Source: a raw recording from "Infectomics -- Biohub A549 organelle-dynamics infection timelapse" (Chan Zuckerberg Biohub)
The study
Live A549 human lung adenocarcinoma cells carrying fluorescent reporters are filmed by correlative label-free and light-sheet microscopy, to collect organelle dynamics with and without virus. With this marker there are 45 dengue fields (five wells) and 9 uninfected fields (one well).

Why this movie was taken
It is one dengue field (MOI 5, well A2) of that collection, not chosen for what it shows. Left: green is G3BP1, a cytosolic protein that gathers in stress granules; magenta is pAL40, a viral infection reporter. From general knowledge, not the record, such flavivirus sensors are anchored in the endoplasmic reticulum and move into the nucleus once cut by the viral protease. Right: label-free phase of the same field, one plane, not recorded in frames 2-41 and 49-50. 67 frames, 30 min apart, 5 to 38 h after infection (from the archive's 'hours post perturbation'); 0.227 µm per pixel. Fluorescence is a projection that may not span the cells' depth, reduced in size, at gamma 0.7 and fixed contrast; the brightest parts can saturate. Bleaching, drift and focus are uncorrected. Virus was added before filming.

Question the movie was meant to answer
What, if anything, happens over time to G3BP1, the infection reporter and the cells after exposure to dengue virus?

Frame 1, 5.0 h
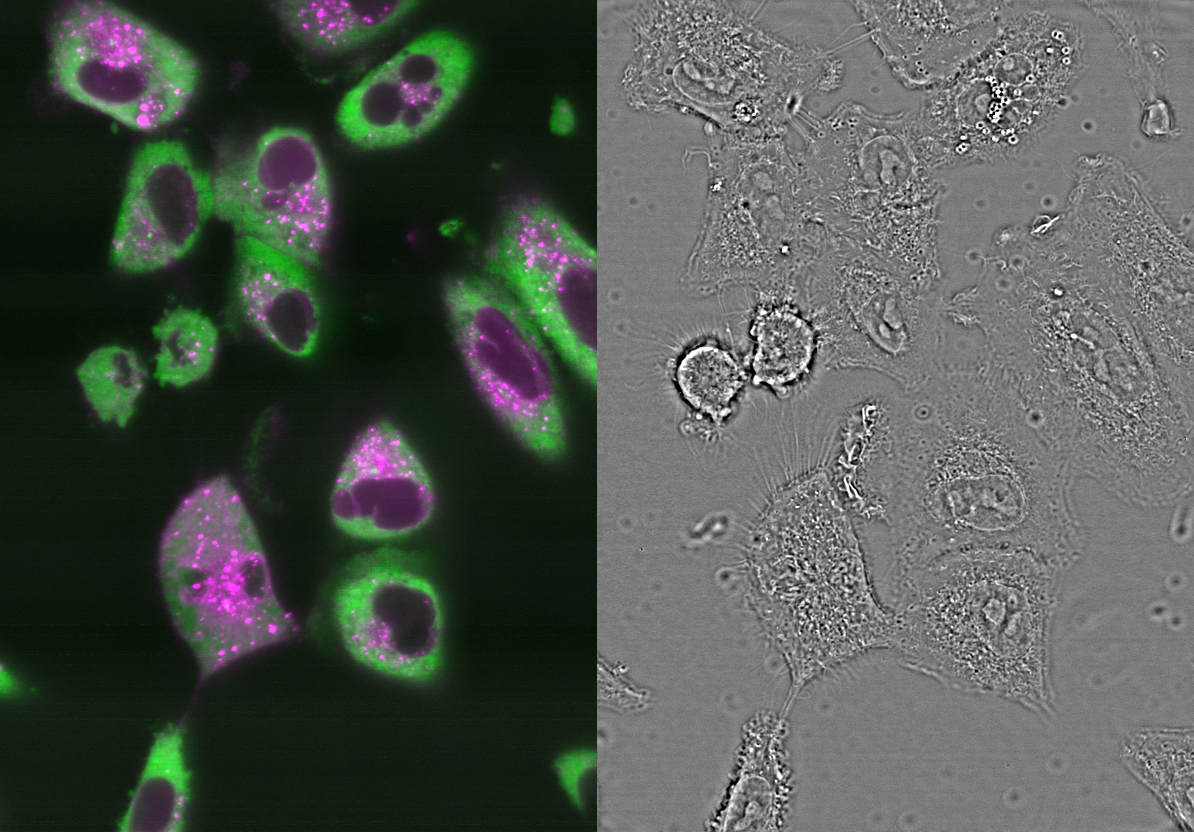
These A549 lung epithelial cells were exposed to dengue virus about five hours ago, and most are still flat and attached. Dengue enters by endocytosis, then its RNA is translated and copied on endoplasmic reticulum membranes, where the viral protease cuts the polyprotein. A sensor of pAL40's presumed type is held on that membrane until the protease releases it to the nucleus, so nuclear gain would report viral protein production. G3BP1 reports a host response: when translation initiation stalls, it condenses with untranslated mRNA into stress granules. Other work suggests that dengue often restrains this response, so infection need not bring granules.

Neither readout looks triggered yet. G3BP1 is spread through the cytosol and excluded from nuclei, with no clear granules. pAL40 lies mainly in cytoplasmic haze and puncta, often beside the nucleus; the puncta are probably reporter aggregates or material in lysosomes, since G3BP1 does not gather in them. Nuclei hold only a faint, even pAL40 signal, the baseline for later comparison.

The cells already differ: reporter level varies, several nuclei are lobed or accompanied by smaller nuclear bodies, and one cell holds refractile droplets, perhaps lipid. Two neighbours are rounded, either just divided or poorly attached; this frame cannot decide, or tie any of it to virus.

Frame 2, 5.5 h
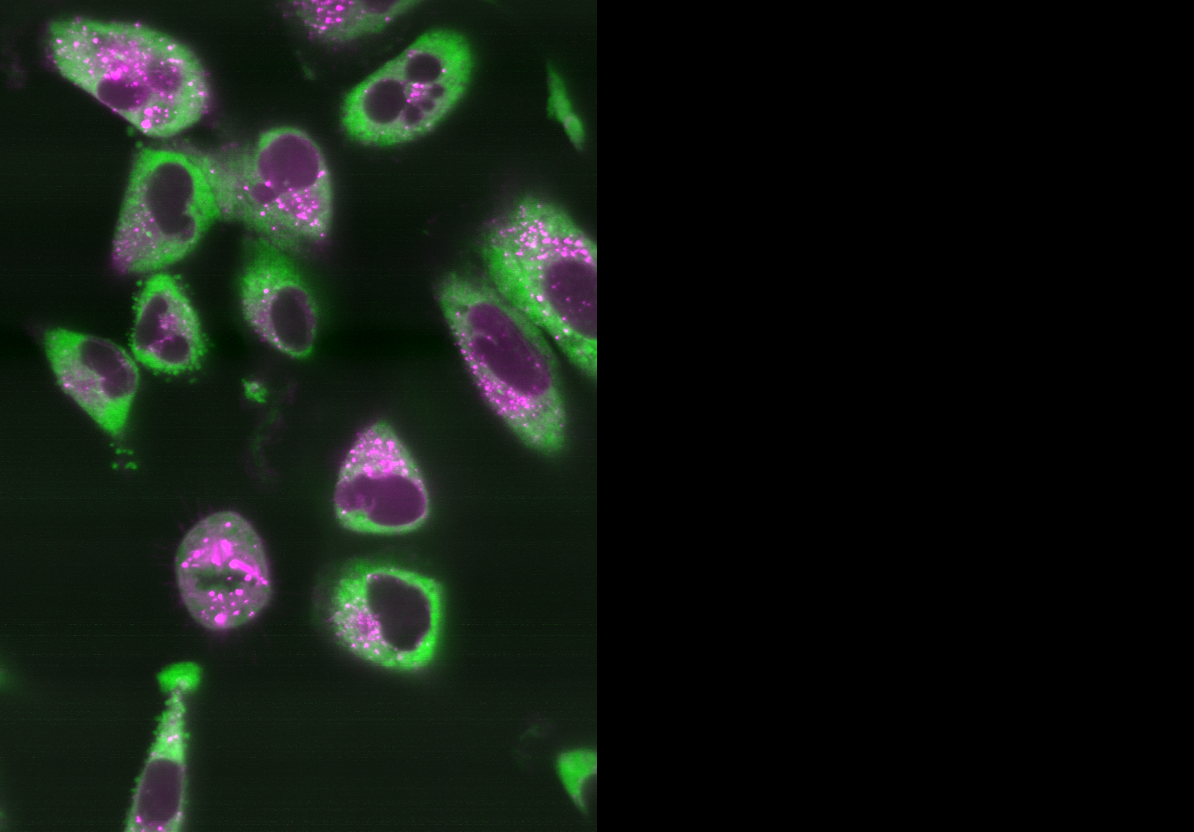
The strongly pAL40-positive cell has entered mitosis. It has pulled in its corners and rounded up, leaving fine retraction fibres, and both reporters now avoid a narrow band across its middle, probably chromosomes aligned near metaphase. pAL40 puncta and elongated clumps lie on either side of that band, as expected if reporter-bearing membranes are kept off the chromosomes. With the nuclear envelope presumably open, pAL40 location cannot report protease activity in this cell until nuclei re-form.

The two rounded neighbours have meanwhile spread and now show clear, lobed nuclei where they had only small irregular gaps. This favours daughters leaving mitosis over poorly attached, dying cells, although the division itself was not seen. G3BP1-filled blebs and fragments still fringe their edges.

Elsewhere, G3BP1 remains diffuse and interphase nuclei show no clear pAL40 gain. Early exposure has therefore not stopped cycling here, but whether these cells are infected remains unknown.

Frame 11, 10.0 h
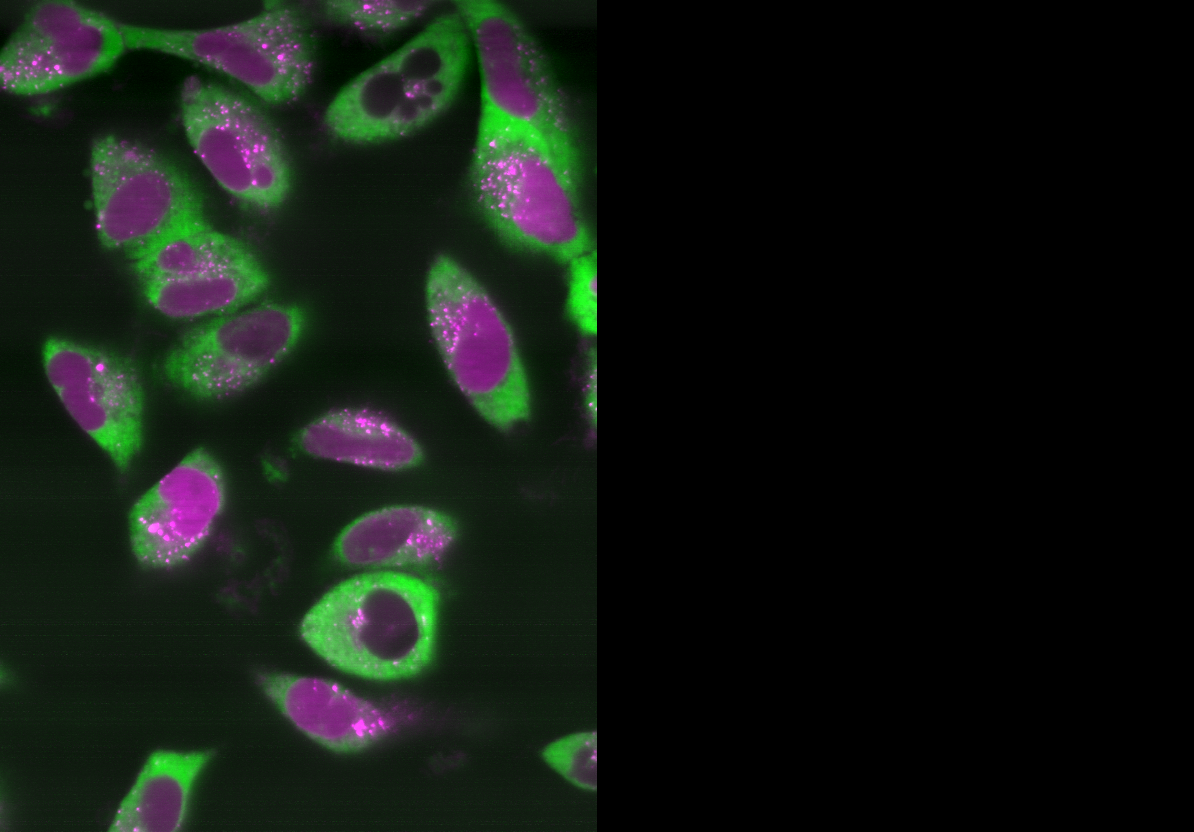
The pAL40 sensor is now accumulating in many nuclei, the first sign that viral protease may be active. Its typical nuclear-to-cytoplasmic ratio rises from about 0.8 at 5 h to about 2. The best evidence is the elongated cell, which stays in interphase: its nucleus brightens gradually while puncta thin out in the cytoplasm, favouring release and import over mitotic mixing. The mitotic cell had split by 6 h, and one daughter's nucleus keeps gaining pAL40 long after re-forming, so trapping at envelope closure alone cannot explain it. In two uninfected fields of the same experiment, nuclei stay about as dim as their cytoplasm at this age, so leakage or rising expression alone is unlikely. A published ER-anchored sensor of this type likewise began entering nuclei about 8 h after dengue infection (PMC9640912).

The response is uneven: the large G3BP1-rich cell and the multilobed cell keep dim nuclei, perhaps because they are uninfected, slower, or low in reporter.

Cycling continues. A second cell rounded up by 8 h, split by 8.5 h, and its daughters have flattened; cells at the upper-left and right edges rounded and divided between 8.5 and 9.5 h. G3BP1 stays diffuse, so any viral translation has not provoked visible stress granules.

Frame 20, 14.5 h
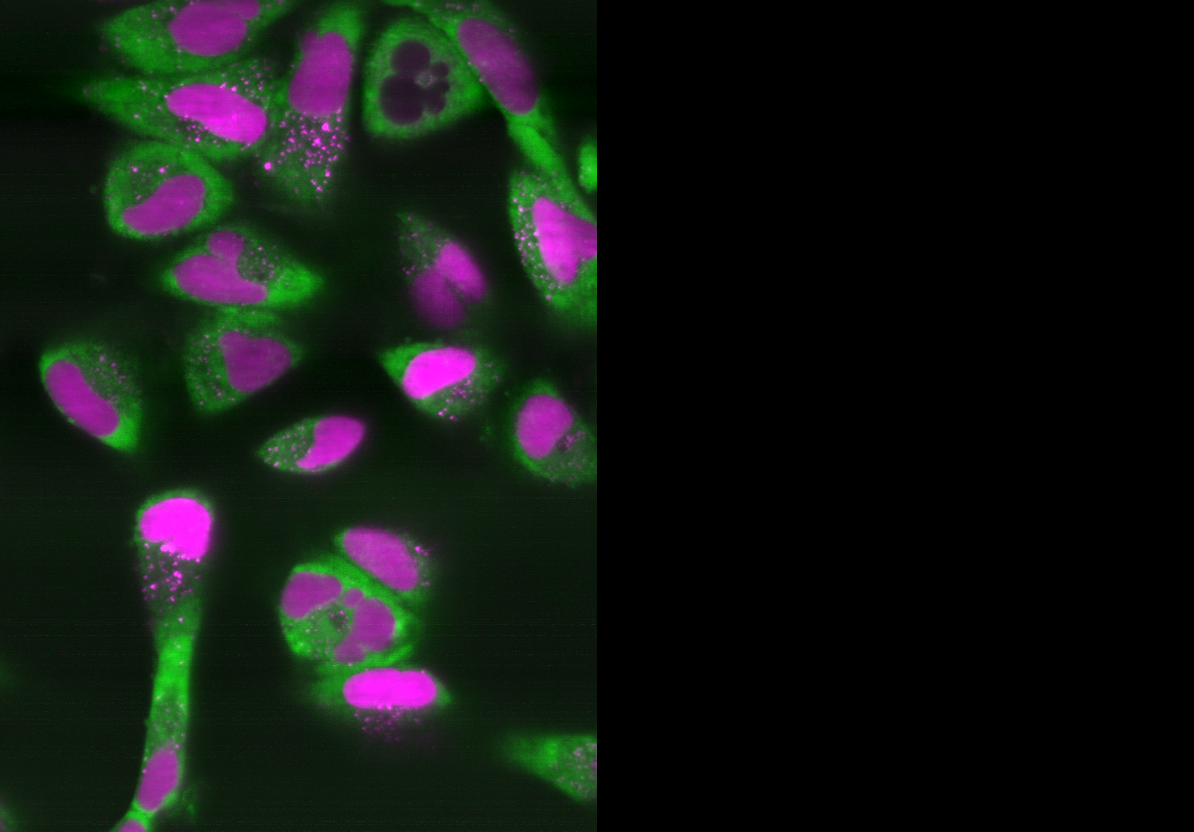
Nuclear pAL40 is now rising across most of the field, including in cells that did not divide; a typical nucleus is about five times brighter than its cytoplasm, while uninfected cells of the same age show no such gain. The cell at the lower centre and a migrating cell that crawled down from the upper edge both reached intense nuclear signal while their envelopes stayed closed, as expected if protease keeps freeing sensor for import. Their puncta also thinned, so part of the membrane pool may be feeding the nucleus.

The elongated cell shows what nuclear pAL40 is: on entering mitosis at 11.5 h it lost that signal into the cytoplasm, so the pool is largely soluble. At 12 h it was still mitotic, and by 12.5 h both daughters' nuclei had refilled; recovery within half an hour fits active import. One daughter now looks faint and blurred, perhaps lifting out of the imaged depth.

The large G3BP1-rich cell also entered mitosis, at 10.5 h, but probably failed to finish dividing. Two bodies were separate at 11 to 12 h, yet by 12.5 h their nuclei lay inside one outline, which stays single with large nuclear lobes and smaller bodies. Furrow regression or fusion would explain this; an overlapping neighbour is less likely. A cell at the lower edge divided at 14 h. The multilobed nucleus remains dim, and G3BP1 stays diffuse, without clear granules.

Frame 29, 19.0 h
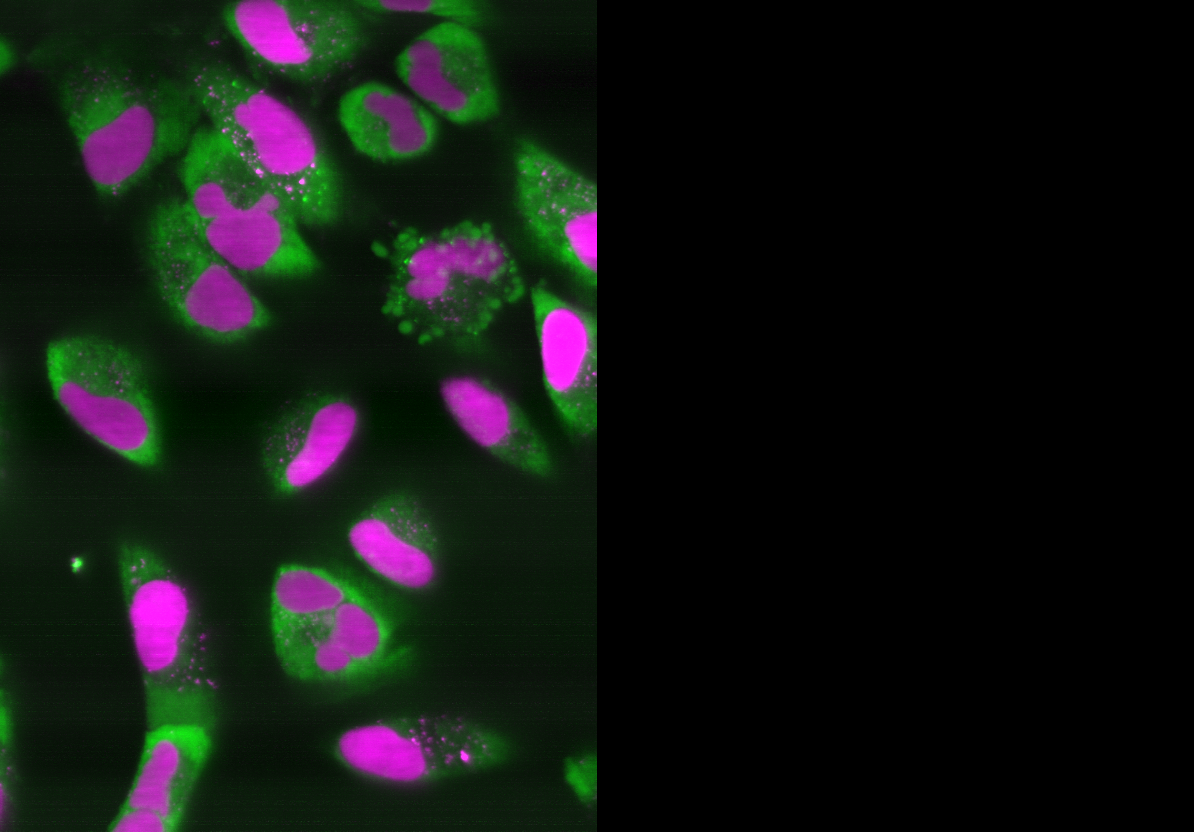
Protease-type sensor release is probably still spreading, and the first G3BP1 granules appear, briefly. The puncta-rich cell near the upper edge stays in interphase while its nuclear pAL40 becomes intense and its puncta thin, fitting cleavage and import without mitotic mixing. At 16 h it suddenly shows bright discrete G3BP1 foci, which are gone by 16.5 h; foci return at 18.5 h and are still present. Neighbours do not change in step, so focus is a poor explanation. Rapid assembly, dissolution and re-formation fit stress granules, as if translation stalled and resumed. Other work found that dengue suppresses such granules (PMC5225315), so the response may be escaping restraint in single cells.

The multilobed cell, the last clear holdout, began gaining faint nuclear pAL40 by about 17 h, rounded into mitosis at 17.5 h and was dividing by 18 h. Its daughters hold moderate nuclear pAL40. The rise started before envelope breakdown, so mitosis alone does not explain it.

One cell has abruptly begun to bleb. The faint daughter noted earlier looked grainy in G3BP1 from 15.5 h but stayed compact through 18.5 h; now it is ringed by G3BP1-filled blebs around irregular, clumped nuclear pAL40. This resembles apoptosis, but blebbing during detachment and re-spreading is possible, and one cell cannot implicate virus. Most other cells keep diffuse G3BP1.

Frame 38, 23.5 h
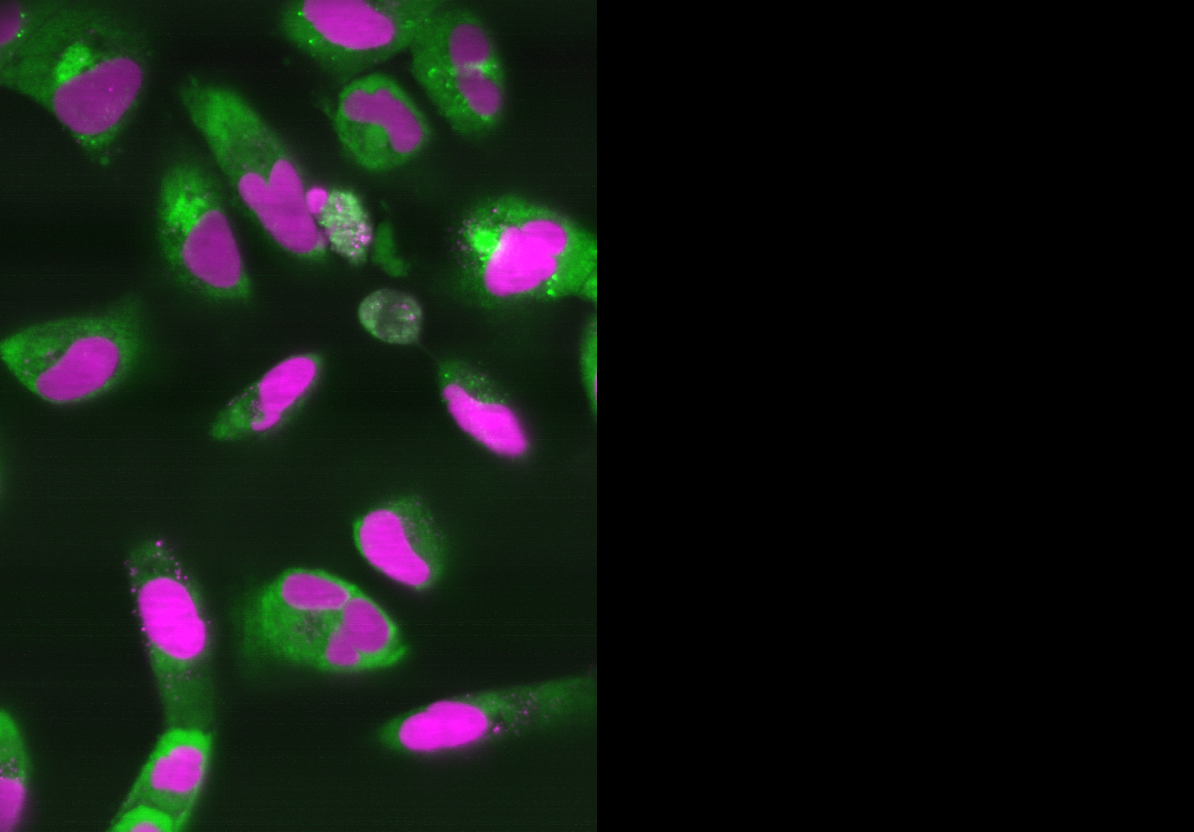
Cells are now dying, and G3BP1 is reorganising in more survivors. The blebbing cell had collapsed by 19.5 h into a small body where G3BP1 and pAL40 mix, implying lost nuclear containment; it stretched out briefly, then rounded without recovering a nucleus. That favours apoptosis over the re-spreading I left open. A second cell dies next, probably the puncta-rich one: its G3BP1 foci lasted to about 20.5 h and had faded by 21 h, it left its neighbours between 21.5 and 22 h, and at 22 h it was rounded and blebbing around a small, compact nucleus. By 22.5 h it was a shrunken body with detached pAL40-filled fragments. Loss of its foci therefore did not mean recovery.

In the strongly pAL40-positive cell that migrated in from the side, small G3BP1 spots by 21 h were followed by a bright clump beside the nucleus at 21.5 h. Similar juxtanuclear patches now appear in the upper-left cell and the left cell of the central pair, and small foci in the cell with the two-part nucleus and its neighbour at the upper edge. The foci resemble stress granules; the patches are larger and may be aggregates, coalesced granules or G3BP1 drawn to viral replication membranes. Other cells with intense nuclear pAL40 keep diffuse G3BP1, so sensor release alone does not predict this response. Uninfected fields of the same age show neither patches nor this nuclear gain, so virus is the likely cause.

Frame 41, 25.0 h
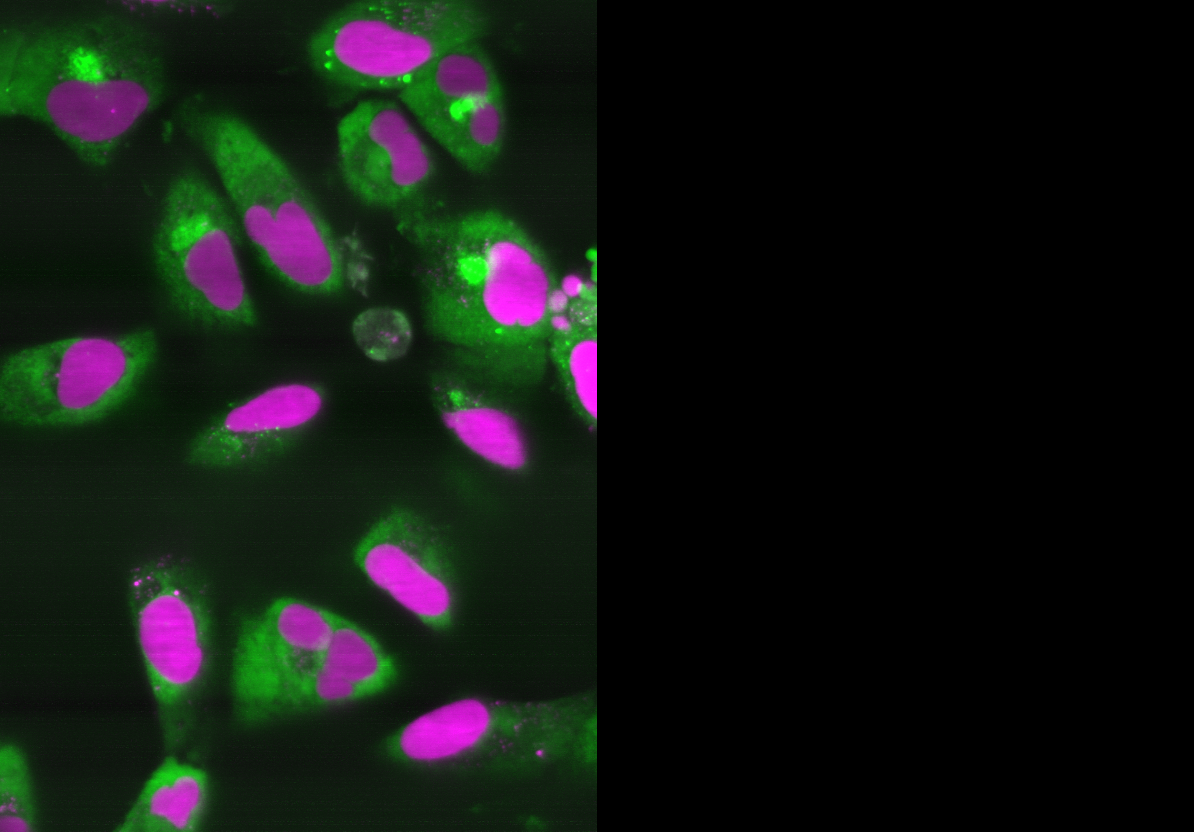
G3BP1 is consolidating into one main juxtanuclear body in several cells, while others keep scattered foci. In the strongly pAL40-positive cell, the clump rounds into a compact body in a nuclear notch. The cell with the two-part nucleus turns a faint patch between the parts into a bright focus by 24.5 h, and the upper-left cell's patch also sharpens. The slim survivor gains a clump by 24.5 h, though it is weaker by 25 h. This placement and persistence fit accumulation near the centrosome, perhaps on remodelled viral membranes or as an aggregate, better than typical dispersed stress granules; coalesced granules remain possible. The upper-edge cell instead carries discrete spots around its nucleus, and several cells with intense nuclear pAL40 keep mostly diffuse G3BP1.

The response is not immediately lethal: the strongly positive cell spreads wider while keeping its clump and its nuclear pAL40. The second dead cell's body has lost most of its fluorescence by 25 h, by leakage, break-up or drift out of the imaged depth; without phase these cannot be separated. Separate blebs filled with pAL40 or G3BP1 appear at the right edge, probably from another dying cell, but their source is not visible.

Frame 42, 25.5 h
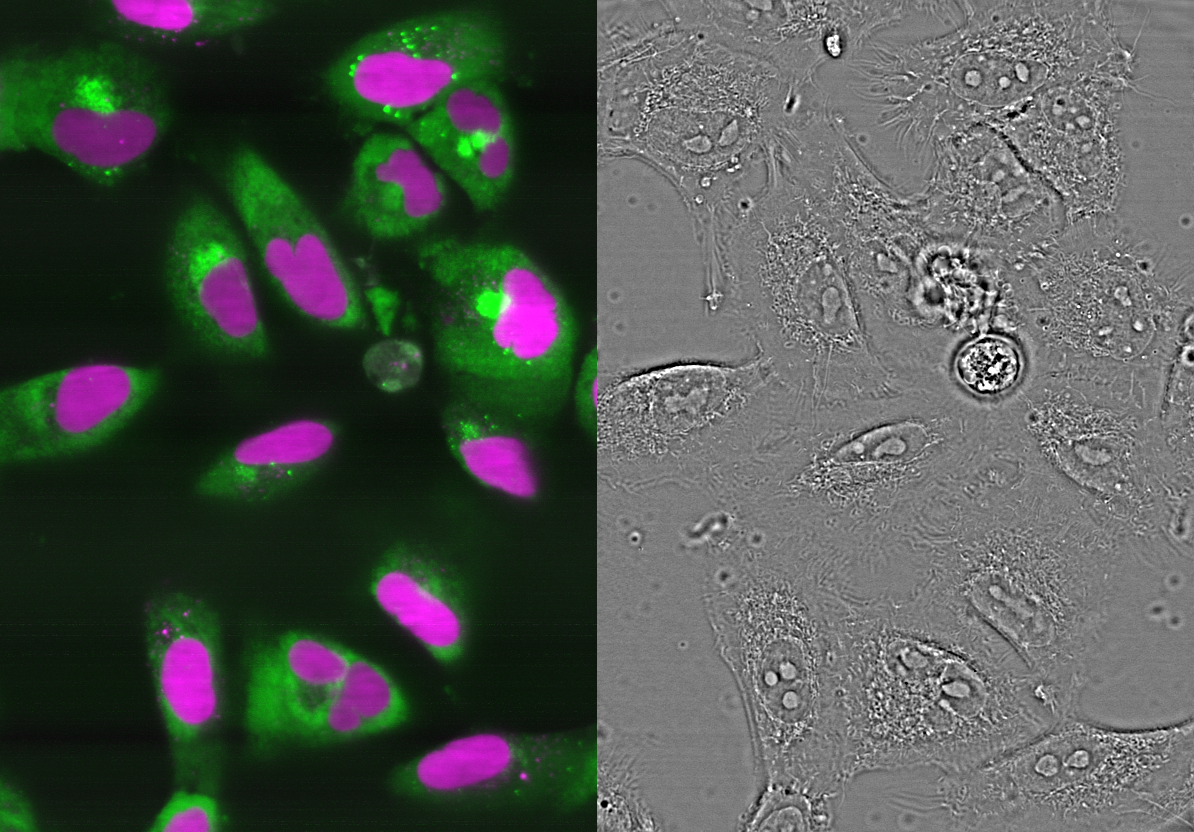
Small discrete G3BP1 foci are multiplying alongside the larger bodies. The cell at the upper edge with intense nuclear pAL40 goes from a few G3BP1 spots at its margin to many beside its nucleus, and the strongly positive cell on the right has spots around its patch. These look more like stress granules than the compact bodies do, so two kinds of G3BP1 assembly probably coexist in the field. A focus change, or more of the cell coming into view, could exaggerate the gain. The round juxtanuclear body persists, while several other strongly positive cells keep mostly diffuse G3BP1.

The returning phase view shows that most reporter-positive cells remain viable-looking: broadly spread, with distinct nucleoli and granular perinuclear cytoplasm. Their thin margins extend well beyond the visible G3BP1, so cells that look slim in fluorescence are not necessarily shrinking. Between them sit a round, refractile corpse and a rough heap of remnants where the second cell died, still attached although its reporters have faded.

